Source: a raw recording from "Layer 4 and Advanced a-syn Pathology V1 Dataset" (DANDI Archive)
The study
Alpha-synuclein preformed fibrils, which seed Lewy-like aggregates, were injected into mouse primary visual cortex (V1), and neuronal calcium was later imaged there in vivo: layer 4 at 3-6 months, and an advanced stage in a different mouse line.

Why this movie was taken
It is one of many runs collected to follow V1 activity after injection; it was not chosen for its content and may be uneventful. Live Scnn1a-Cre:GCaMP8s mouse 1101, 4 months after injection, spontaneous activity run; fibril or control is not stated. Two-photon imaging of GCaMP8s, mainly in layer 4 excitatory neurons; it brightens when they fire and does not label aggregates. Left: fluorescence, fixed contrast. Right: same field, dF/F against each pixel's 30th percentile in this clip, 0% (black) to +64% (white); fine speckle is noise and embossed edges are tissue motion. The clip is 59.6 s from a longer run (raw frames 1135-1734 of 3000, 10 Hz), 4 frames averaged into each, about 0.4 s apart, so brief events are blurred. Frames were rigidly aligned and smoothed; bleaching is uncorrected. Scale not recorded; the view may be rotated or mirrored.

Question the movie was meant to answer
During a spontaneous run, which cells in this field change in calcium signal, if any, when, how often, and separately or together?

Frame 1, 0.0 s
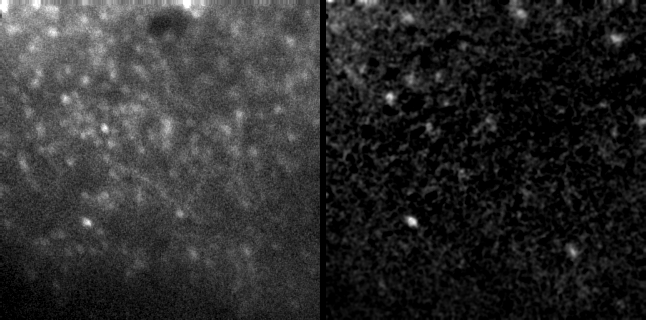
Layer 4 excitatory neurons in the visual cortex of a live mouse are resting between sparse bursts of firing. These cells take input from the thalamus and from each other, and pass it on mainly to layers 2/3. When one fires, calcium enters through voltage-gated channels and GCaMP8s brightens, then dims over a fraction of a second or more as calcium is cleared, so the signal is an indirect, smoothed report of spiking. With no stimulus scheduled, activity should come from recurrent circuitry, thalamic drive and changes in arousal. In other work, alpha-synuclein aggregates alter synapses and excitability, but this animal's treatment is not stated and aggregates are unlabelled.

Many small somata or neurite segments glow weakly over diffuse neuropil; a thin oblique process is probably a dendrite or axon, and the dark oval gap near one edge is probably a blood vessel, which lacks indicator. Only a few scattered spots stand above their own baseline: most strongly a compact one beyond the main cluster of cells, another within that cluster, and weaker ones elsewhere. Their neighbours stay near baseline, so activity looks sparse rather than field-wide. Whether these signals are rising or decaying cannot be told from one frame.

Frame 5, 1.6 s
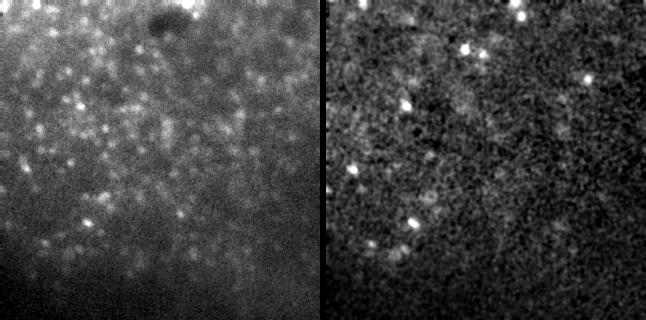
Several layer 4 neurons become active over this interval, but with staggered onsets rather than as one volley. Two neighbouring cells below the vessel brighten by 0.4 s and stay up, and one of them climbs steeply now. One near the field's edge rises at 1.2 s and brightens further, while one within the main cluster and another far across the field brighten only in this last frame. Meanwhile a cluster cell active at the start fades over about a second, as expected when firing stops and calcium is cleared.

The compact cell beyond the cluster stays raised throughout, though it wavers between about 30 and 50% above its surroundings, and a cell beside the vessel, near the field's edge, is just as strong. In fly visual neurons jGCaMP8s signals halve in about 0.2 s (PMC10060165), so repeated firing is likely. The paired cells may share excitatory input, but one episode cannot show that.

Diffuse neuropil is also higher now, yet it fluctuates between frames, and the cell-free vessel gap brightens with it, so scattered light or an overall brightness change could contribute. Image detail stays equally sharp, which gives no sign of a focus shift. A brief network-wide upswing is therefore unproven.

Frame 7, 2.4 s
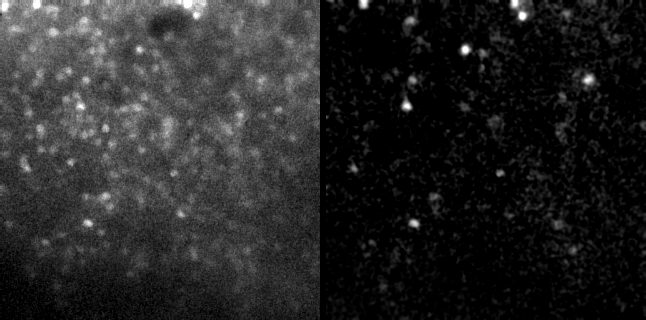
The brief co-activity is breaking up: some layer 4 neurons stop or slow their firing while others keep calcium high. Of the pair below the vessel, one cell reaches its peak at 2.0 s, about 90% above its surroundings, and stays bright, while its partner drops by 2.0 s and then holds lower; a cell beside the main cluster, near the field's edge, fades stepwise. These declines fit clearance of calcium as firing slows. The cluster cell, the far cell, the compact cell beyond the cluster and the cell beside the vessel remain well above baseline, so probably received more spikes. The pair's split shows that any shared input does not keep both cells equally active.

Just above the active cluster cell, a neighbour rises modestly and holds, and a small spot farther off emerges, so onsets remain staggered.

Diffuse neuropil drops, most sharply between 2.0 and 2.4 s, while the brightest cells persist. Waning network input could do this, but the vessel gap dims too, so an overall brightness change could contribute; either way, the strong signals do not depend on the raised background.

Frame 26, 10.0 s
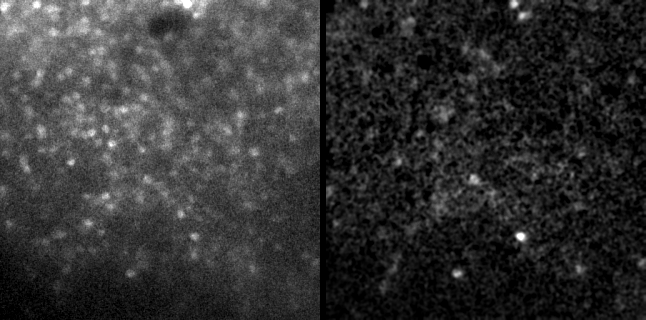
The layer 4 neurons active in the earlier episode taper off over several seconds, and a different sparse set takes over. By 3.6 s the far cell, the bright cell below the vessel and the cluster cell have lost about half or more of their signal, while the compact cell still holds about two-thirds of its own. The order then reverses: the compact cell is weak by about 5 s, whereas the bright cell below the vessel stays raised to about 7 s and its partner, quiet since 2.8 s, returns near 5.6 s. The cell beside the vessel fades slowest of all and is still raised at 10.0 s. Such declines outlast calcium clearance, so firing probably tapered.

An outer cell in the dim tissue climbs gradually and peaks at 6.8 s. A cell at the lower side of the cluster peaks at 7.2 s and flickers until about 8.8 s, and another outer cell appears by 7.6 s and remains active. By 9.2 s a third cell beyond the cluster has turned on, and it peaks at 10.0 s, with a weaker spot between it and the cluster. Activity therefore passes between cells with staggered, partly overlapping episodes, not one synchronous volley.

Neuropil is modestly raised at 10.0 s, no more than at 6.8 s; the strong somatic rise stands out well above it.

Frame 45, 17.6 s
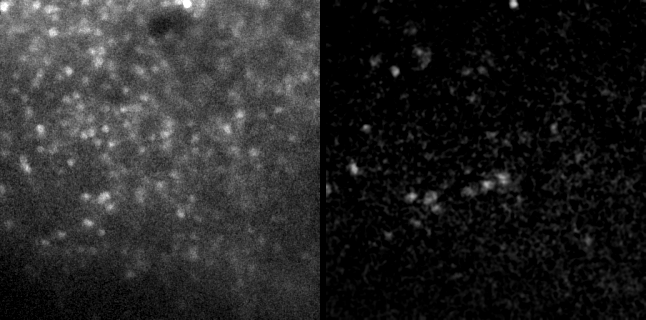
The layer 4 network passes through a quieter moment, then recruits a larger group of neurons than before. The strongly active cell beyond the cluster falls to about a third of its peak by 11.2 s but rises again at 12.8 s for about two seconds, so it fired in at least two episodes. By 12.4 s several neurons along the cluster's lower margin are active, including the compact cell from the opening, and by 13.6 s the activity includes more cells along that margin and a strong one across the field. A second cell across the field turns on abruptly at 14.0 s, and two on the vessel side of the cluster are active at about the same time.

The first distant cell stays high through 16.4 s and is weaker by 17.6 s, probably after repeated firing. Along the margin, the outermost cells fade while others farther in remain active or join from 15.2 to 17.2 s, leaving a loose row at 17.6 s. The overlap suggests shared thalamic or recurrent input, but the changing membership and spread of onsets argue against calling it one volley or a travelling wave.

Neuropil is low at 15.2 and 17.6 s while these cells stay bright, so a general background rise does not explain their signals.

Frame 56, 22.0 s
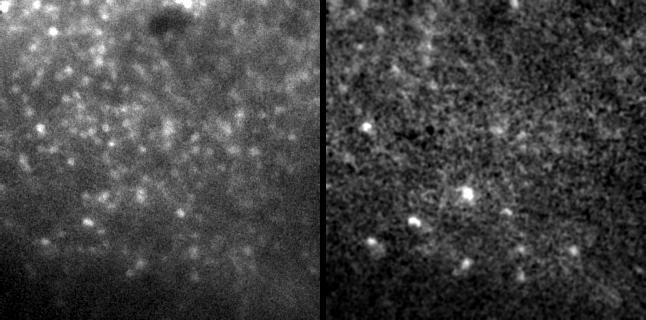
The layer 4 network goes nearly quiet again, then recruits a widely spread group of neurons. The loose row along the cluster's lower margin breaks up: one cell is still strong at 18.4 s, but the row is weak by 19.2 s and mostly near baseline by 20.0 s, as expected when firing stops and calcium is cleared.

One cell in the dim outer tissue leads the next episode, rising by 20.4 s and staying active. A second outer cell, the one already active around 7.6–10 s, returns at 21.2 s. At 22.0 s a strong margin cell, the compact cell from the opening, several scattered outer cells and one on the far side of the cluster join, six of them within a single 0.4 s step, while the second outer cell fades beside a newly active neighbour. This near-coincidence suggests shared thalamic, recurrent or arousal-related drive.

Neuropil also rises broadly, to its highest level so far, consistent with that input, though the vessel gap brightens as well. A few spots in the cluster darken for this one frame, when the tissue also jolts sideways by much less than a cell's width. The strong, selective somatic signals remain more convincing than the diffuse rise.

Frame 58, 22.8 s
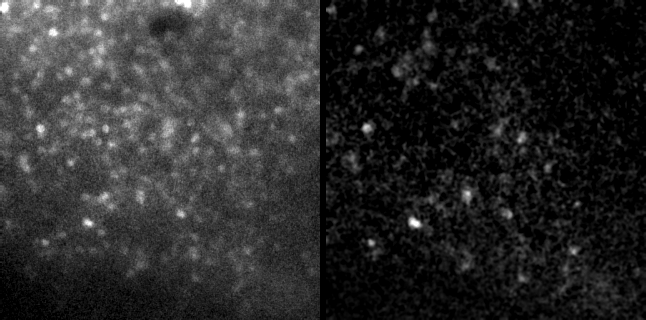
The widespread co-activation in layer 4 breaks up more slowly than the general dimming suggests. Neuropil falls steeply between 22.4 and 22.8 s and lowers the brightness of every cell with it, but measured against their surroundings many group members are still raised: the strong margin cell slips only from about 48 to 35%, the cell on the far side of the cluster from 50 to 38%, and several outer cells hold. One outer cell does return to baseline within 0.8 s, as expected when firing stops. The compact cell from the opening instead brightens at 22.4 s and remains the strongest, so it is probably still firing. Whatever drive brought the group together did not set a common duration.

Recruitment has not quite ended: a cell across the field rises clearly at 22.4 s and holds. A diffuse patch among the cells nearer the vessel also brightens briefly, perhaps local neurites or out-of-focus cells.

The neuropil decline fits waning shared input, but the vessel gap dims in parallel, so an overall brightness change could be part of it. The unequal cell-by-cell changes are firmer evidence of neuronal activity.

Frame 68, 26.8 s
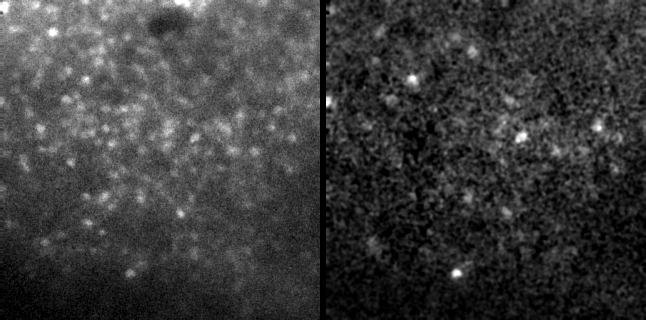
The layer 4 network runs down to two persistently active neurons, then abruptly recruits a scattered group again. The compact cell that outlasted the last co-activation fades gradually and is near baseline by 26.8 s, too slow for calcium clearance alone, so its firing probably tapered. A cell on the cluster's lower margin instead climbs again to a peak near 24.4–24.8 s before weakening, probably from renewed firing.

Between 26.0 and 26.8 s, widely separated cells turn on together: one far out in the dim tissue, one on the vessel side of the cluster, and two across the field, with another cut by the field's edge slightly ahead. At least three are repeat participants: the outer cell was active from 7.6 to 10 s and again at 21.2 s, the vessel-side cell at 2.4 and 14.0 s, and one across-field cell at 14.0 and 22.8 s. Such timing suggests shared drive reaching changing combinations of cells.

Neuropil is raised at 26.4–26.8 s, but it was almost as high at 25.6 s with few strong cells, so the two are not tightly coupled. A few spots darken for a single frame without any overall loss of sharpness.

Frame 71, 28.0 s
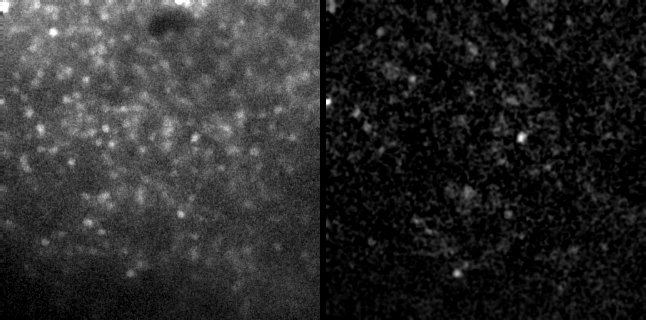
The scattered group recruited by 26.8 s breaks up at different rates, leaving one layer 4 neuron clearly dominant among those fully in view. Of the two cells across the field, the more distant loses most of its signal by 27.2 s, consistent with calcium clearance after a short burst. The other brightens further at 27.2 s and barely declines by 28.0 s, so it probably kept firing after its partners slowed or stopped. The far outer cell drops quickly at first and then lingers at a moderate level, while the cell on the vessel side of the cluster holds until 27.6 s before weakening. A cell cut by the field's edge goes the other way, growing stronger at 27.6–28.0 s. As in earlier episodes, near-coincident recruitment does not set a common duration.

Neuropil stays raised at 27.2 s, when two of these cells are already dimming, and falls mainly by 27.6 s. That lag suggests it does not simply mirror these somata; waning distributed input or an overall brightness change could explain the drop. Apart from the edge cell, no comparably strong cell strengthens or joins.

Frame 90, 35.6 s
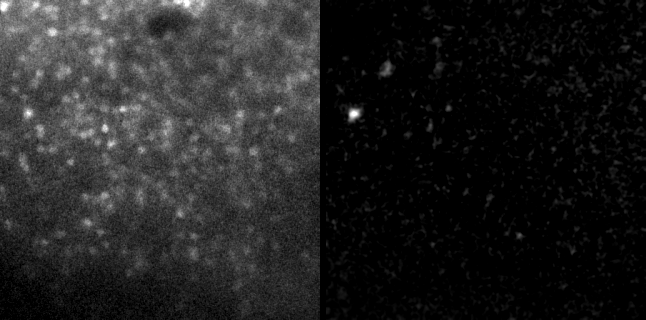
Layer 4 recruits its largest group so far in stages, then falls nearly silent except for one persistent neuron. The previously dominant cell and the lingering far outer cell are near baseline by 29.2 s, when three cells along and beyond the cluster's lower margin, the compact cell among them, are already active; all three turned on at 28.4–28.8 s. By 30.4 s two neighbours on the cluster's flank have joined, having risen from 30.0 s. By 32.0 s the margin row has gained members, two outer cells have strengthened, and one inner margin cell has dimmed while its neighbour has become bright.

This margin was also active from 12 to 18 s, but of the five cells brightest along it now, only the compact cell and one inner cell took part then. Local shared input is possible, but a fixed ensemble is not shown. Most cells decline over about two seconds and are weak by 34.4 s. One flank cell stays raised for more than 5 s, dipping near 34.4–34.8 s and recovering by 35.2 s, probably through repeated firing.

Neuropil rises with the first margin cells at 28.8 s, is low at 29.2 s, raised at 30.4–32.8 s, then drops sharply by 33.2 s, faster than the cells do. It could reflect wider input or an overall brightness change.

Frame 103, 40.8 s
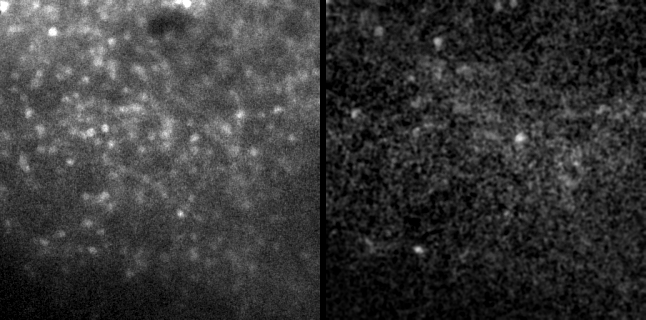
Layer 4 drops to near silence and then reactivates weakly, with a few strong neurons standing out from a broad neuropil rise. The persistent flank cell dims from 35.6 s and is weak by 37.2 s, probably as its repeated firing ends. A cell between the cluster and the vessel turns on abruptly at 36.0 s. By 36.8–37.2 s a second flank cell has strengthened, and one cell far across the field and another in the outer tissue have joined. Most are weak or near baseline by 38.4 s, so this was a short, staggered episode.

At 40.8 s the across-field cell that dominated at 28.0 s and one in the outer tissue stand out, while the vessel-side cell, never fully silent, is moderately active again. The across-field cell's return, after episodes near 14, 23 and 27 s, shows that single neurons re-enter different groupings.

Neuropil rises modestly at 37.2 and 38.8 s and most at 40.8 s. The tissue stays in register and equally sharp in these frames, so movement is not evident. Distributed or arousal-related input could raise the diffuse signal, as could an overall brightness change; the compact somatic signals are firmer evidence of firing.

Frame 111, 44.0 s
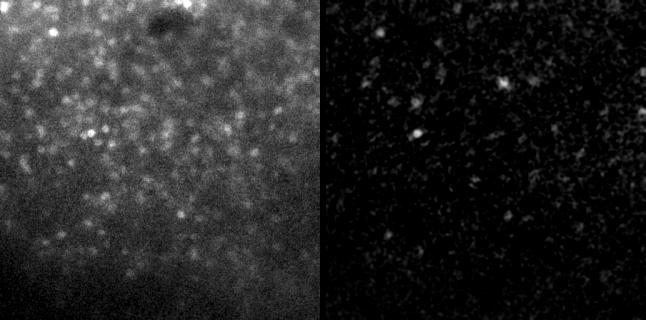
The broad upswing in layer 4 gives way to sustained activity in one main-cluster neuron, with weaker, staggered partners. The across-field cell and the outer cell that stood out at 40.8 s weaken by 41.2 s and are near baseline by 42.0 s, consistent with calcium clearance after short bursts. The cluster neuron is still modest at 41.2 s, about 50% above its surroundings by 41.6 s, and stays strong through 43.6 s before dimming at 44.0 s, so it probably fired repeatedly.

Other cells overlap with it only partly. A cell on the cluster's flank is active from about 42.0 to 42.8 s, and two outer cells are strongest at 42.8–43.2 s. One of these lies a few cell widths from the compact cell of the opening episode, which itself stays silent. At 43.2 s more scattered cells join briefly, including one of two neighbours below the vessel; the other rises at 43.6 s and strengthens by 44.0 s while the first fades.

Neuropil is low at 42.0 s, climbs to a peak at 43.2 s, then drops sharply by 43.6 s. The dominant neuron stays bright throughout, so its activity is not a by-product of that background, whether input or an overall brightness change drives it.

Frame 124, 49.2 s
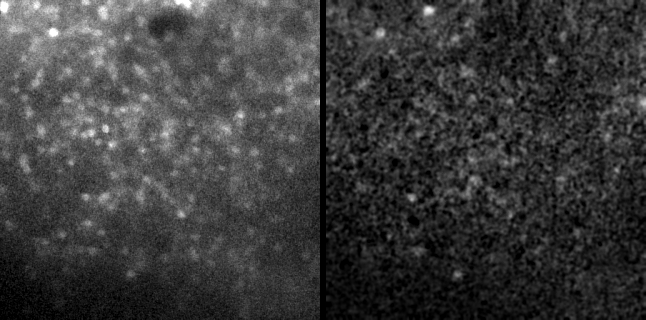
Layer 4 activity passes from the main cluster to dispersed neurons, mostly through overlapping individual episodes. The dominant cluster neuron weakens through 44.8 s and is near baseline by 46.4 s, a gradual fade suggesting its firing tapered. A cluster cell just vessel-ward of it, already raised at 44.0 s, holds to 44.8 s, falls by 45.6 s and returns by 47.2 s, probably from separate bursts. The outer cell active since 42.8 s lingers to 44.8 s, then drops; a farther outer cell follows at 45.6 s, is quiet at 47.6 s and reappears by 49.2 s. A lower-margin cell is active from 46.4 s and strongest at 48.0 s.

On the vessel side, a cell near the field's edge fluctuates but stays weakly raised through much of 45–47 s, while its neighbour is strong only at 45.6–46.0 s. Another cell there rises between 48.4 and 49.2 s.

Neuropil is low at 47.2–47.6 s, then rises broadly to 49.2 s. The oblique process also stands out more from 48.4 s, while the image as a whole does not sharpen, so calcium in that neurite is at least as likely as a focus shift. Few somata become strongly active with this rise, which argues against equally widespread firing.

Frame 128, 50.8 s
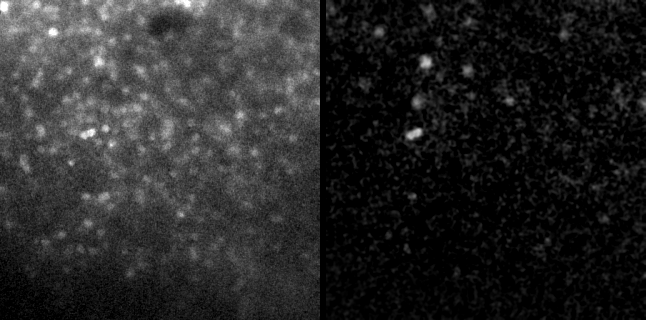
Layer 4 activity re-concentrates in a few neighbouring neurons of the main cluster and its vessel side while the broad neuropil rise subsides. One cluster cell brightens modestly at 49.6 s, slips back at 50.0 s and rises strongly at 50.4 s, probably from a small burst followed by a larger one. A cell on the vessel side turns on abruptly at 50.4 s and holds, as a weaker neighbour strengthens and then dims slightly. By 50.8 s a second cell touching the first cluster cell has joined at similar brightness, and a fainter, more diffuse one between these groups is still rising. The tight grouping is compatible with shared local or thalamic input, but onsets are again staggered.

The outer cell, the lower-margin cell and the cell near the vessel-side edge, all active at 49.2 s, fade over about a second or more, consistent with firing that tapers or stops.

Neuropil falls stepwise through 50.8 s, opposite to the new somatic signals, so a general background rise cannot explain them.

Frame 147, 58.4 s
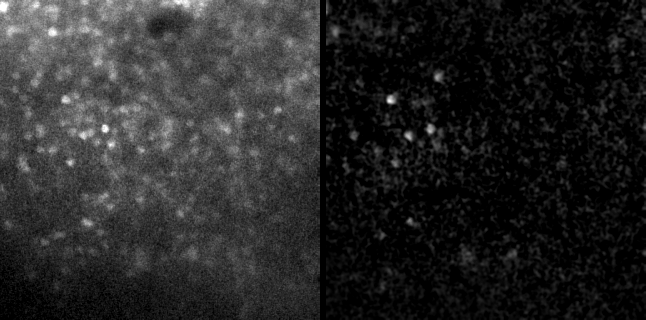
Layer 4 activity narrows to a very few neurons, then slowly widens again around two persistently active ones. A cell on the flank of the main cluster, near baseline at 50.8 s, jumps at 51.6 s, peaks at 52.0 s at about 85% above its surroundings, and stays raised through 58.4 s with partial dips near 55.6 and 57.6 s. That far outlasts GCaMP8s decay after a short burst, so it probably fired repeatedly. A lower-margin cell nearly as bright at 52.0 s is almost gone by 53.2 s, suggesting a short burst.

The touching cluster pair fades by 53.2 s. One member then returns by 54.4 s, peaks at 54.8–55.2 s at about 60%, and declines only partly, so it is the second persistent cell; its partner brightens weakly and briefly, so proximity does not bind their firing. By 58.0–58.4 s another cluster cell and a vessel-side cell, faint earlier, have strengthened, with weaker ones nearby and in the outer tissue.

Neuropil is very low from 52.8 to 53.6 s, then higher around the cluster at 54.4 and 57.2–57.6 s, perhaps from local input or an overall brightness change. The flank cell stays raised throughout, so its signal is its own.

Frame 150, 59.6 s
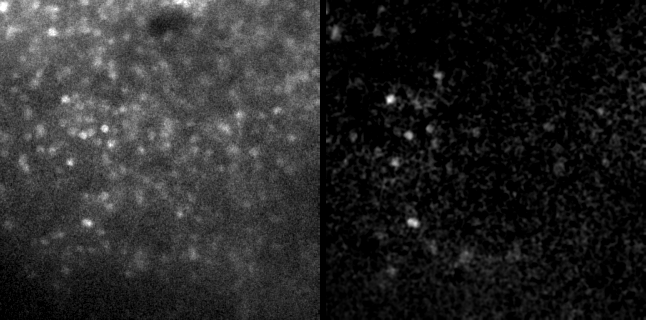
The layer 4 network ends the clip with the flank cell still persistently active while partners join and drop out around it. It dips slightly at 58.8 s, then recovers and stays bright to 59.6 s. Raised since 51.6 s, it probably kept firing repeatedly. The compact cell from the opening episode, beyond the cluster's lower margin, climbs from faint at 58.4 s to strong at 59.2 s and is only slightly lower at 59.6 s, suggesting a fresh burst after more than 20 quiet seconds. The persistent cluster cell is strongest at 58.8–59.2 s and then dims, while its near neighbour weakens and a cell on the cluster's lower side builds slowly. The vessel-side cell only flickers at a moderate level.

Neuropil rises at 58.8 s and is low by 59.6 s, when the flank and compact cells remain bright, so neither simply follows the background.

Across the minute, activity came as sparse, staggered episodes, with occasional near-coincident recruitment of changing groups. Without knowing this animal's treatment, none of this can be attributed to alpha-synuclein.

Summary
Layer 4 excitatory neurons combine thalamic and recurrent input, and GCaMP8s reports their firing indirectly through calcium. Over the minute, most cells stayed near baseline while small, changing groups became active. Staggered activity in the first seconds tapered over 5–10 s and gave way to individual episodes by 10.0 s. A loose group along the cluster's lower margin and across the field was active from 12.4 to 18 s. Widely spread groups turned on nearly together at 22.0 and 26.8 s, then broke up at unequal rates: at 28.0 s one cell still dominated among those fully in view. The largest co-activation built up from 28.4 s and peaked at 30.4–31.2 s. Some neurons held high calcium far longer than a short burst should allow: a flank cell from 30.0 to about 37 s, a cluster cell at 41.6–43.6 s, and another flank cell and a cluster cell to the end from 51.6 and 54.4 s. These probably fired repeatedly. Neuropil rose and fell by up to about 15%, tending to rise when new cells turned on. The cell-free vessel gap followed it, so scattered light or an overall brightness change may contribute; sharpness and alignment give no sign that focus or movement explains it.

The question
The movie largely answers this for the clip. Eighty-two sites rose at least 30% above their surroundings at some point, in the main cluster, along its lower margin, near the vessel and in the outer tissue. On average about 7% of them were active at once, and most had only one or two clear onsets in the minute. Several recur: the compact cell at 0–6, 12–15, 22–26, 28–33 and 58–59.6 s; a cell across the field near 14, 23, 27–29 and 41 s; an outer cell near 8–10, 21, 27, 43, 45 and 49 s. Most activity is separate or partly overlapping, but not independent: up to 17 sites were active together at 31.2 s, more than nearly all versions with each cell's timing shifted at random (P about 0.004). The six onsets at 22.0 s alone are borderline (P about 0.06). No field-wide somatic volley appeared. Limits remain: averaging blurs brief events, sites were chosen for being active, and a cell active most of the time raises its own baseline and is understated. Nothing here bears on alpha-synuclein.

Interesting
1. The lower margin was recruited more than once (12–18 and 28–34 s), but of the five cells brightest along it the second time only two had taken part before. In other work, layer 2/3 of visual cortex holds both stable and transient ensembles (PMC8376248); this looks like changing membership rather than one fixed ensemble. Confidence is moderate for the turnover, low for its cause. Test with pairwise correlations over all 3000 frames against time-shifted traces, then visual stimulation to compare tuning.

2. Neuropil rises coincide with somatic onsets (r about 0.45) yet are far more uniform across the field than the cells. In layer 2/3 of mouse V1, neuropil is likewise much more coherent than cell-to-cell activity (PMC5519560), so distributed input is plausible, but the vessel's matching change leaves a brightness artefact possible. Confidence is moderate for the association. Test with a laser-power monitor or a second, activity-independent fluorophore, plus pupil and locomotion tracking.

3. Episodes lasting over 5 s in single cells, while partners fade, suggest repeated firing, though slow calcium clearance is possible. In another fibril model, layer 2/3 of somatosensory cortex showed raised spontaneous activity and synchrony at nine months (PMC8643497), but long episodes also occur in two other recordings of this dataset, whose treatment is also unstated. Confidence is moderate. Test with cell-attached recording during imaging, and compare episode lengths once treatment is known.

